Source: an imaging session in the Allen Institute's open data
# Over a single hour, VIP cells in one mouse's visual cortex came to fill the gaps left by missing images

VIP interneurons in mouse visual cortex are known for ramping up when a familiar, expected image fails to appear. This session caught a trained mouse on the day it first met such gaps. A surprise signal might be expected to be strongest for the first few omissions and then fade. These cells did the opposite. They barely responded for a quarter of an hour, although the mouse's licking shows that the gaps already mattered to it. Their response then grew until it was more than ten times its starting size.

The cells also behaved differently once the task was over. Before the hour began, a plain grey screen had left them nearly silent whenever the mouse rested. Afterwards the same screen was accompanied by five minutes of intense activity in several of them, even while the mouse sat still with a small pupil. The simplest reading is that a slow drive built up in these cells, that pictures held it in check, and that each gap let some of it show. The growth is measured; that explanation is a hypothesis from one mouse.

## The circuit and the experiment

VIP cells are inhibitory neurons named for the vasoactive intestinal peptide they make. Other work shows that they mainly inhibit somatostatin interneurons, which inhibit pyramidal cells and also inhibit VIP cells in return. Active VIP cells can therefore loosen the brake on the local circuit. They follow locomotion and are suppressed by many high-contrast patterns (Millman et al., 2020, eLife), and acetylcholine from the basal forebrain excites them (Alitto and Dan, 2013, Frontiers in Systems Neuroscience).

In this Allen Institute recording, 13 VIP cells were imaged 31 times a second in layer 2/3 of primary visual cortex, 175 µm deep, in a four-month-old male. Nine were clear cell bodies. Four were faint profiles that may be dendrites or cells just out of focus. Activity is given as the percentage rise in fluorescence of the calcium indicator GCaMP6f above its resting level (ΔF/F), averaged over all 13 unless stated. That resting level includes a large background, so dim cells give smaller values. Calcium signals exaggerate bursts, so a tenfold rise need not mean ten times as many spikes.

For an hour, natural images flashed for 250 ms with 500 ms of grey between them, and the mouse earned water by licking within 750 ms when the image changed. It knew the eight images from 26 earlier sessions. New today were 170 omitted flashes, each stretching the grey interval to 1.25 s. Five minutes of grey came before and after the task, and a 30-second film then played ten times.

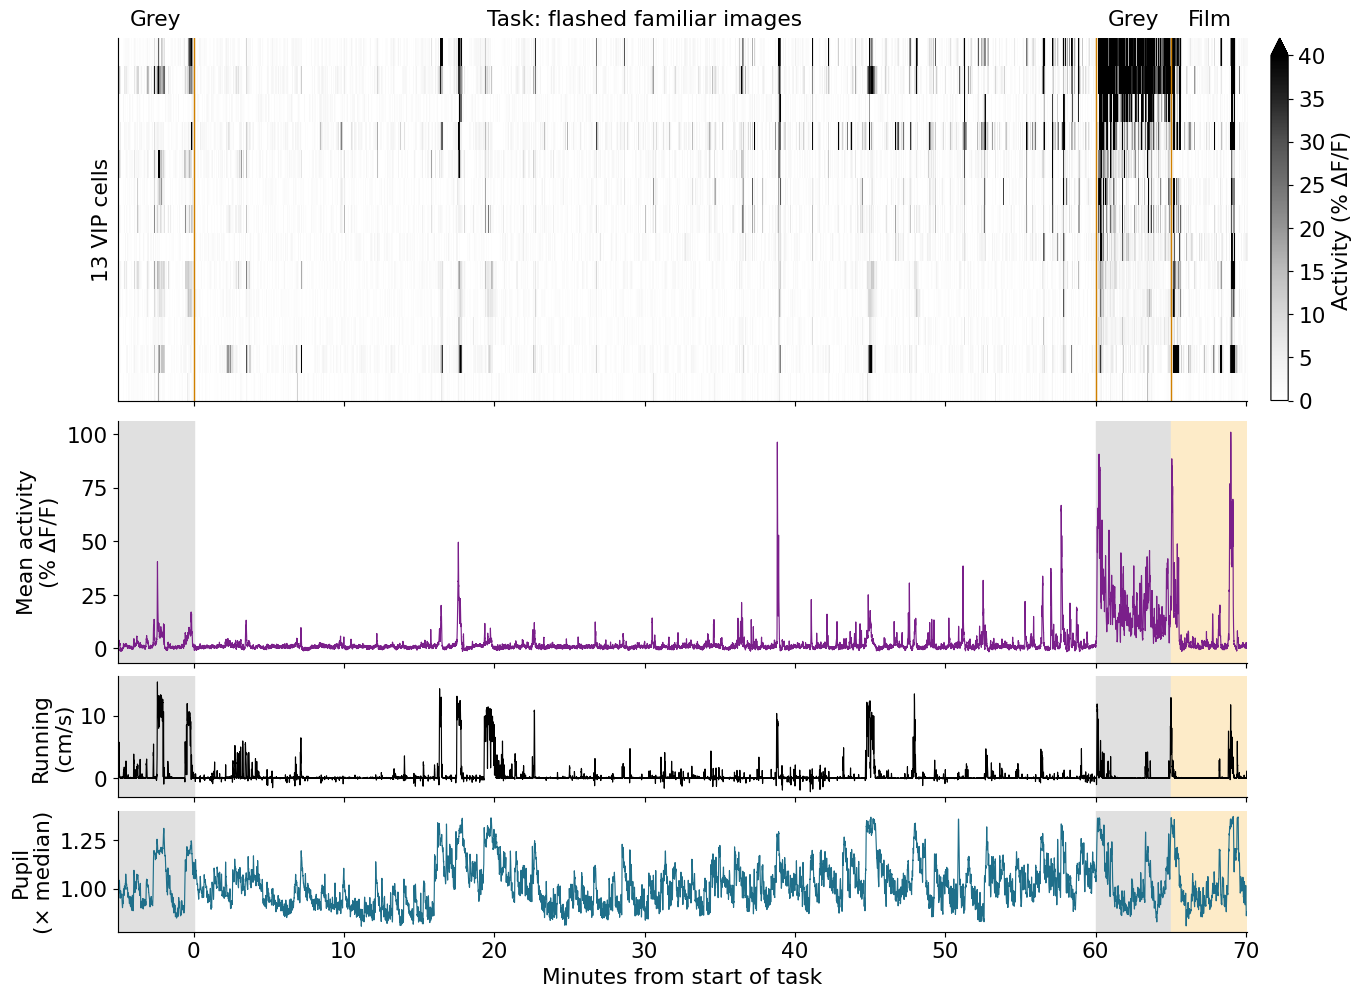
The whole session shows how quiet these cells were for most of it, how their bursts thickened in the second half, and how different the two grey periods were. The mouse ran for only about 6% of the task. It caught 102 of 141 changes and licked on 6 of 20 sham changes. It showed no sign of giving up: its hit rate rose from 56% in the first quarter-hour to 90% in the last, while impulsive licks fell from 29% to 16% of repeated images. Much of the gain in hits was a matter of timing, because on 25 of the 39 misses the mouse licked just too late. Counting those, it responded to 81% of changes in the first quarter-hour and 93% in the last.

## The response to a missing image

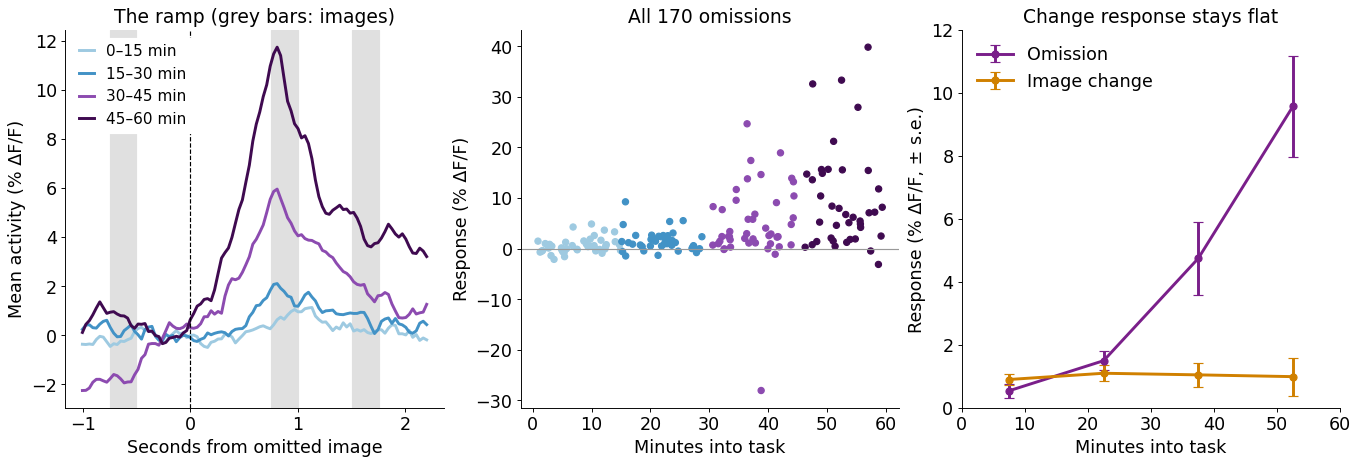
**1. The omission ramp grew throughout the hour.** In successive quarter-hours, the cells rose by an average of 0.5%, 1.5%, 4.7% and 9.6% by the end of a gap. Response size tracked time in the task with a rank correlation of 0.57. The trend was upward in all 13 cells and significant in 11. The first omission of all gave 1.5%, and the first ten averaged about zero. Early on, 16% of omissions produced a response beyond the normal range for repeated images; in the last quarter, 69% did. The one deeply negative point in the figure is an omission that fell during a large burst already under way.

The pupil widened somewhat over the hour, but this does not account for the growth. With the mouse still and its pupil within 8% of its median diameter, the four values were 0.5%, 1.7%, 6.1% and 11.3%. Allowing for pupil, running, recent licks and rewards, and brain motion left the correlation with time at 0.51.

Slow drift of the focal plane is a more serious rival, since the typical cell body became 46% brighter against its background during the task. Yet the growth was at least as steep when each cell body was measured against its own brightness at the time. One cell that dimmed by 14% still raised its response from 1.3% to 14%. The surrounding mesh of VIP processes showed a tenfold increase too. The probable cause is a real shift in the balance of excitation and inhibition reaching these cells.

**2. The cells climbed during grey, and the next image cut them off.** In the second half of the task, activity rose smoothly through the moment when the image was due. It peaked about 60 ms after the following image appeared and fell by half in another 0.4 s. Firing inferred from the calcium signal reached nearly five times its pre-omission level in the last quarter-second of the gap. It was back at that level 100 to 250 ms after the image returned. The ramp did not detectably depend on which picture had gone missing.

Six cells supplied 85% of the summed response. Late in the task, the same six dipped slightly, by 0.2–0.6%, after the onset of each ordinary repeated image. No cell was reliably excited by that onset. A miniature ramp also emerged in the ordinary half-second gaps: 0.03% in the first half of the task, which is indistinguishable from zero, and 0.31% in the second.

The ramp and its suppression by familiar images are established (Garrett et al., 2020, eLife). Electrical recordings in this task also find that visual cortical neurons ramp straight through an omission, with no distinct response to the missing image (Nitzan and Buzsáki, 2025, Science Advances). The likely mechanism is that each picture recruits inhibition, perhaps from somatostatin cells, and that VIP cells recover from it as the grey goes on.

**3. The mouse reacted to omissions before these cells did so in strength.** When it had not just been licking, it licked at the image that ended a gap on 62 of 94 occasions (66%), against 23% for ordinary repeats. It seems to have often treated the returning image as a change. This habit was fully present in the first quarter-hour (15 of 19 occasions), when the ramp was barely detectable, and was no stronger in the last (14 of 23).

Nor did the ramp predict the choice. Over 48 occasions in the second half, it averaged 8.8% before a lick and 10.3% when the mouse held back, a difference well within chance. A large ramp in these cells was evidently not needed for the gap to affect behaviour. A plausible guess is that the longer pause lets other visual neurons recover from adaptation, so that the old picture looks new.

## Activity beyond the omissions

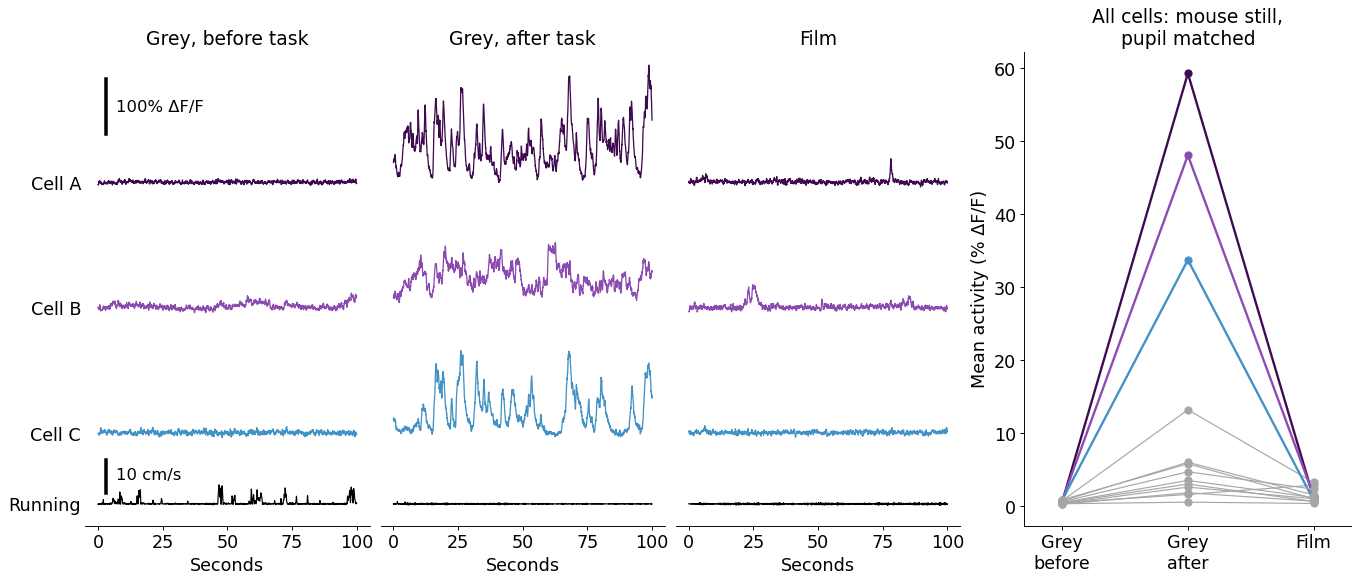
**4. At rest, the same grey screen left the cells nearly silent before the task and several intensely active after it.** With the mouse still and pupil size matched, activity averaged 0.6% on the first grey screen, which is about the noise floor, and 14.2% on the second. Motionless rest after the task thus brought more activity than running had before it (7.9%). The episode began with a brief run about two seconds after the flashes stopped, but it long outlived that run. In still periods with a small pupil, it declined only from 16% in the second minute to 10.5% in the fifth.

Three cells, shown in the figure, supplied 77% of this activity, averaging 59%, 48% and 34%. The first two had doubled in resting brightness since the first grey screen, but the third had dimmed. It produced no large calcium transients on the first grey screen, 18 in the entire hour of the task, and 43 in the five minutes that followed. Cells with larger omission ramps tended to be more active on the late grey screen (rank correlation 0.69), although part of that match arises because bright cells give larger signals in both. The third cell had only a small ramp, and may need more than a second of grey to get going. The episode could reflect the same drive as the ramp, or a separate rebound from an hour of flashes.

During the film, activity in the still mouse fell back to 1–2%. That return to quiet argues against an optical artefact or failing cells. It suggests that patterned input restrains them, though the episode may also have been running its course. Any restraint was neither instant nor absolute. The film began just as the mouse was running with a wide pupil, and the cells averaged 33% on its first pass before dropping to about 2% on the second. A later bout of running took them to 48% for 20 seconds with the film still playing. Arousal can apparently override visual suppression in these cells.

**5. The growth extended beyond omissions, but not to everything.** Population bursts in the still mouse, more than four seconds after any omission, rose from about 0.1 a minute in the first quarter-hour to 3 a minute in the last. Running on the grey screen came with 33% activity after the task against 7.9% before it, even though the later running was slower. The rise was still about threefold once the cells' changing brightness was allowed for. Both observations count against the idea that the cells simply learned to recognise omissions.

A uniform increase in gain does not fit either. A change of image raised activity by about 1.0%, where comparable repeats gave nothing, and this response stayed flat: 0.9%, 1.1%, 1.0% and 1.0% across the quarters. It did not need a reward, averaging 1.0% on both hits and misses. Licks at repeated images brought only 0.2%, so licking alone does not explain it, but the mouse reacted to nearly every change, and the new picture cannot be separated from that reaction. Responses to the 19 running bouts within the task also showed no clear trend, although so few bouts make a weak test. The clearest growth was in activity when no picture was present. A rising background drive, opposed by strong inhibition whenever an image appears, could produce this pattern.

## One population with different preferences

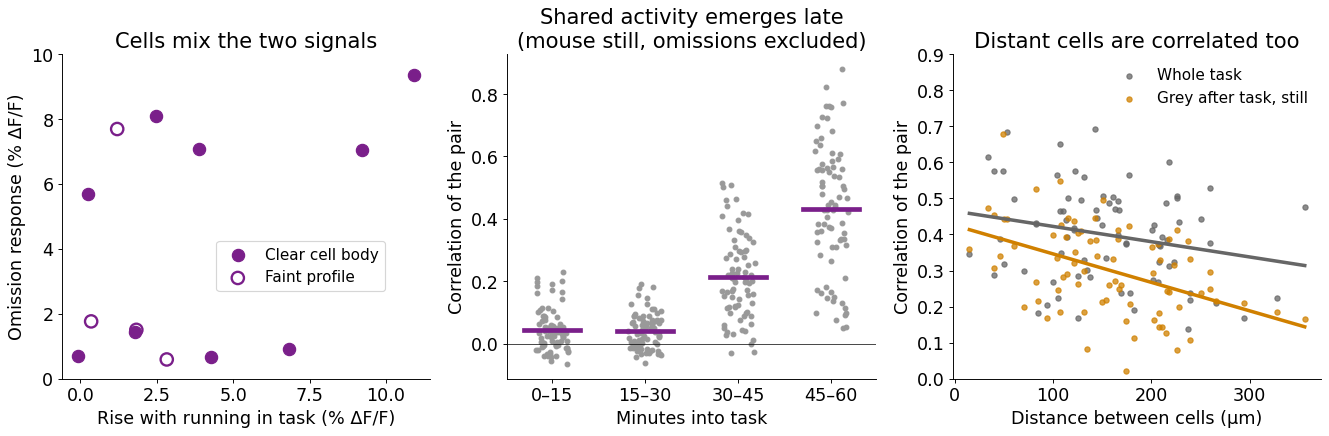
**6. Cells weighted running and omissions differently.** Three cells had large omission responses, about 6–8% over the hour, yet hardly followed running during the task (correlations of 0.04–0.12). Three others followed running well (0.43–0.51) and had omission responses below 1%. Three did both, and they included the two cells that running raised most, by 9% and 11%. The remaining four had small ramps and at most a moderate link to running. The pattern of omission responses across cells repeated between alternate omissions (correlation 0.92), and the pattern for running repeated between the two halves of the task (0.74). One preference did not reliably predict the other, and no cell was suppressed by either.

The division depended on the setting. On the first grey screen, running raised the three omission-preferring cells by 4–6%, not far short of the 6–8% in the three running-preferring cells.

Running itself was an uneven predictor. An 18-second run came with 19% activity, whereas a 46-second run two minutes later, only a little slower and with the same pupil size, came with 2.9%. The cells may follow an internal signal, such as acetylcholine release, that only loosely accompanies movement. Their differing preferences could reflect different mixtures of that input and local visual inhibition, or different VIP subtypes. Thirteen cells cannot distinguish discrete classes from a continuum.

**7. The cells shared occasional bursts across the whole field, increasingly so late in the hour.** On a half-second timescale, all 78 pairs were positively correlated during the task. The average was 0.40, against less than 0.01 when the traces were shifted in time, and a single shared fluctuation carried about 45% of the variance. Much of this came from brief bursts: without the most active 36 seconds of the hour, the average fell to 0.22.

With the mouse still, omissions excluded and all surrounding fluorescence discounted, the correlation was 0.30 over the whole task, but 0.04, 0.04, 0.21 and 0.43 in successive quarter-hours. For the first half-hour the resting cells had almost no activity to share. The six strong ramping cells shared their good and bad trials too, with an average correlation of 0.40 between their responses to individual late omissions, beyond the slow growth.

Distance mattered little. Pairs closer than 150 µm averaged 0.42 during the task and more distant pairs 0.38, a difference within chance. This is what an intermittent common input spread over several hundred micrometres would produce. The late grey period hinted at something more local. Its three dominant cells lay within about 50 µm of one another, and correlations then fell with distance (rank correlation −0.42). That slope halved and lost significance once surrounding fluorescence was fully discounted, and the trio sat in the bright centre of the field, where signals are easiest to see. A local team of VIP cells is possible but not demonstrated.

## What this suggests about the circuit

This session shows that the omission response of VIP cells need not be a fixed property, even in a trained mouse viewing thoroughly familiar pictures. The same cells would have been called almost unresponsive in the first quarter-hour and strongly responsive in the last. Their activity on a blank screen also depended on something that running and pupil size did not reveal.

What that something is remains a guess. An hour of repeated images might gradually weaken inhibition onto VIP cells or strengthen a top-down input that anticipates the next flash. Alternatively, a slow change of state might raise their excitability: the mouse drank 0.74 ml of water, grew less impulsive and had been under the microscope ever longer. Time, reward, performance and experience of omissions all advanced together, so this recording cannot separate them, nor exclude a cumulative effect of the imaging light. If the first encounter with omissions taught the circuit something lasting, the next day's ramp should start large. If the cause is a daily change of state, it should start small and grow again.

Somatostatin and pyramidal cells were not recorded. If the known wiring applies, however, this patch of cortex met a returning image under quite different inhibitory conditions at the end of the hour than at the start, although the pictures and the rules had not changed.

